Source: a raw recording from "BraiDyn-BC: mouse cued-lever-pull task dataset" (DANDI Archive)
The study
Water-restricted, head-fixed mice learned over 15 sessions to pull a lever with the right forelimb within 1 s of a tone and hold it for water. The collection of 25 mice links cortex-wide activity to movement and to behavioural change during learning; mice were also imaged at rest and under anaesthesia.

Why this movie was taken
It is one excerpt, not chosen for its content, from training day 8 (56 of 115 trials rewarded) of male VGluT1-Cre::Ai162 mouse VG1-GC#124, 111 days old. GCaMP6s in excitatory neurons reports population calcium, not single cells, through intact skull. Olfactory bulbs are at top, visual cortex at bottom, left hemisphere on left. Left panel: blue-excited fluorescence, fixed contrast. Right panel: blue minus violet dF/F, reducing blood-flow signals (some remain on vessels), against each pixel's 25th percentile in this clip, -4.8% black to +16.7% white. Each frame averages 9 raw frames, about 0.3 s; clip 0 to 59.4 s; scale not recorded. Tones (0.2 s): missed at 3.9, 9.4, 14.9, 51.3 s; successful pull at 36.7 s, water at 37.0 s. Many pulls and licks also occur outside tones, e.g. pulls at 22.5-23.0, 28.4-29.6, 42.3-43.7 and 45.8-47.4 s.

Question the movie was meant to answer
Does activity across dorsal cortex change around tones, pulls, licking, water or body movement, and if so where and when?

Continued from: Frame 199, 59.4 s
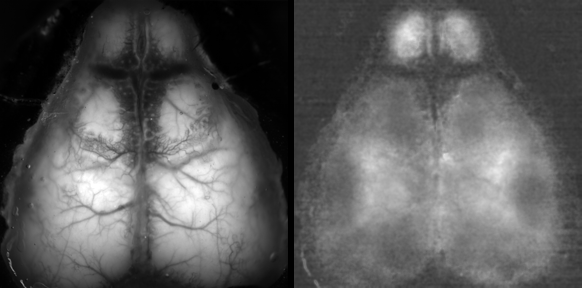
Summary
Excitatory neurons across dorsal cortex work as a linked bilateral network, driven by thalamic and recurrent input. GCaMP6s pools their calcium by region and prolongs each event. In this half-trained mouse the network alternated between patterned lulls and broad surges. Thirteen abrupt rises were seen, and each began within about 0.3 s of a recorded lick or pull. Four followed missed tones (from 4.2, 9.6, 15.0 and 51.6 s), one was the rewarded trial (36.6 s), and eight came without a tone, with self-initiated licks or pulls (19.5, 22.5, 25.5, 28.2, 32.4, 42.6, 45.6, 56.7 s).

Most surges took a similar course: broad or frontolateral activity gave way to probable limb, trunk and parietal areas, then most cortex collapsed within about a second, often into paired sensorimotor troughs (12.3 s). At 59.4 s the clip ends in the limb and trunk phase. Activity lasted longest after water, to about 41 s, while licking and pulling went on. The olfactory bulbs usually peaked late in a surge, as frontal cortex quieted. Movement with sensory feedback, plus arousal, probably drives the cycle; sniffing probably drives the bulbs.

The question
Yes, though causes overlap. Activity rises bilaterally after all four missed tones, but licking followed each within 0.3-0.5 s, so cue and lick cannot be separated. Eight surges without tones show that the tone is not needed. In another mouse, two missed tones without licking gave a small rise and a continued fall, so the tone's own effect stays open.

Licking goes with frontolateral and lateral activity, near reported tongue-jaw cortex (PMC6859494). Pulls go with probable forelimb, limb and trunk areas on both sides; the left, opposite the pulling limb, leads clearly at 39.0 s, but the right leads at 10.8 s. Mean cortical activity tracks body movement closely (correlation 0.88 over 2 s bins). Water came once, amid licking and pulling, so no reward signal can be isolated. Regions are inferred from position, though flash responses in this mouse support visual cortex. One excerpt cannot address learning.

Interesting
1. The bulbs follow their own schedule: dark in quiet waiting (14.1-14.7, 49.8-51.3 s), brightest late in surges (17.1, 41.1, 59.4 s), about 0.6-0.9 s behind cortex overall. This could mean sniffing bouts timed to arousal. I am confident of the timing, less of the cause. Recording nasal airflow, then briefly blocking a nostril, would test it.

2. Lateral, probably whisker or orofacial, cortex rises weakly on both sides while the bulbs are low, with no lick or pull recorded (14.1, 36.0-36.3, 49.8-51.3 s), before tones. This could be face movement or anticipation. Confidence is moderate for the pattern and low for its meaning. Face video and randomised tone intervals would separate them.

3. The sinus and draining veins flare at nearly every surge onset, including 32.4 s, ahead of strong cortical calcium at 45.6 and 56.7 s. The raw image does not shift sideways, so a venous pressure or volume change, or vertical movement, explains this better than sideways motion or neurovascular coupling. I am fairly sure the signal is not neuronal, unsure of its source. Separate violet traces and calcium-insensitive fluorophore controls would help.

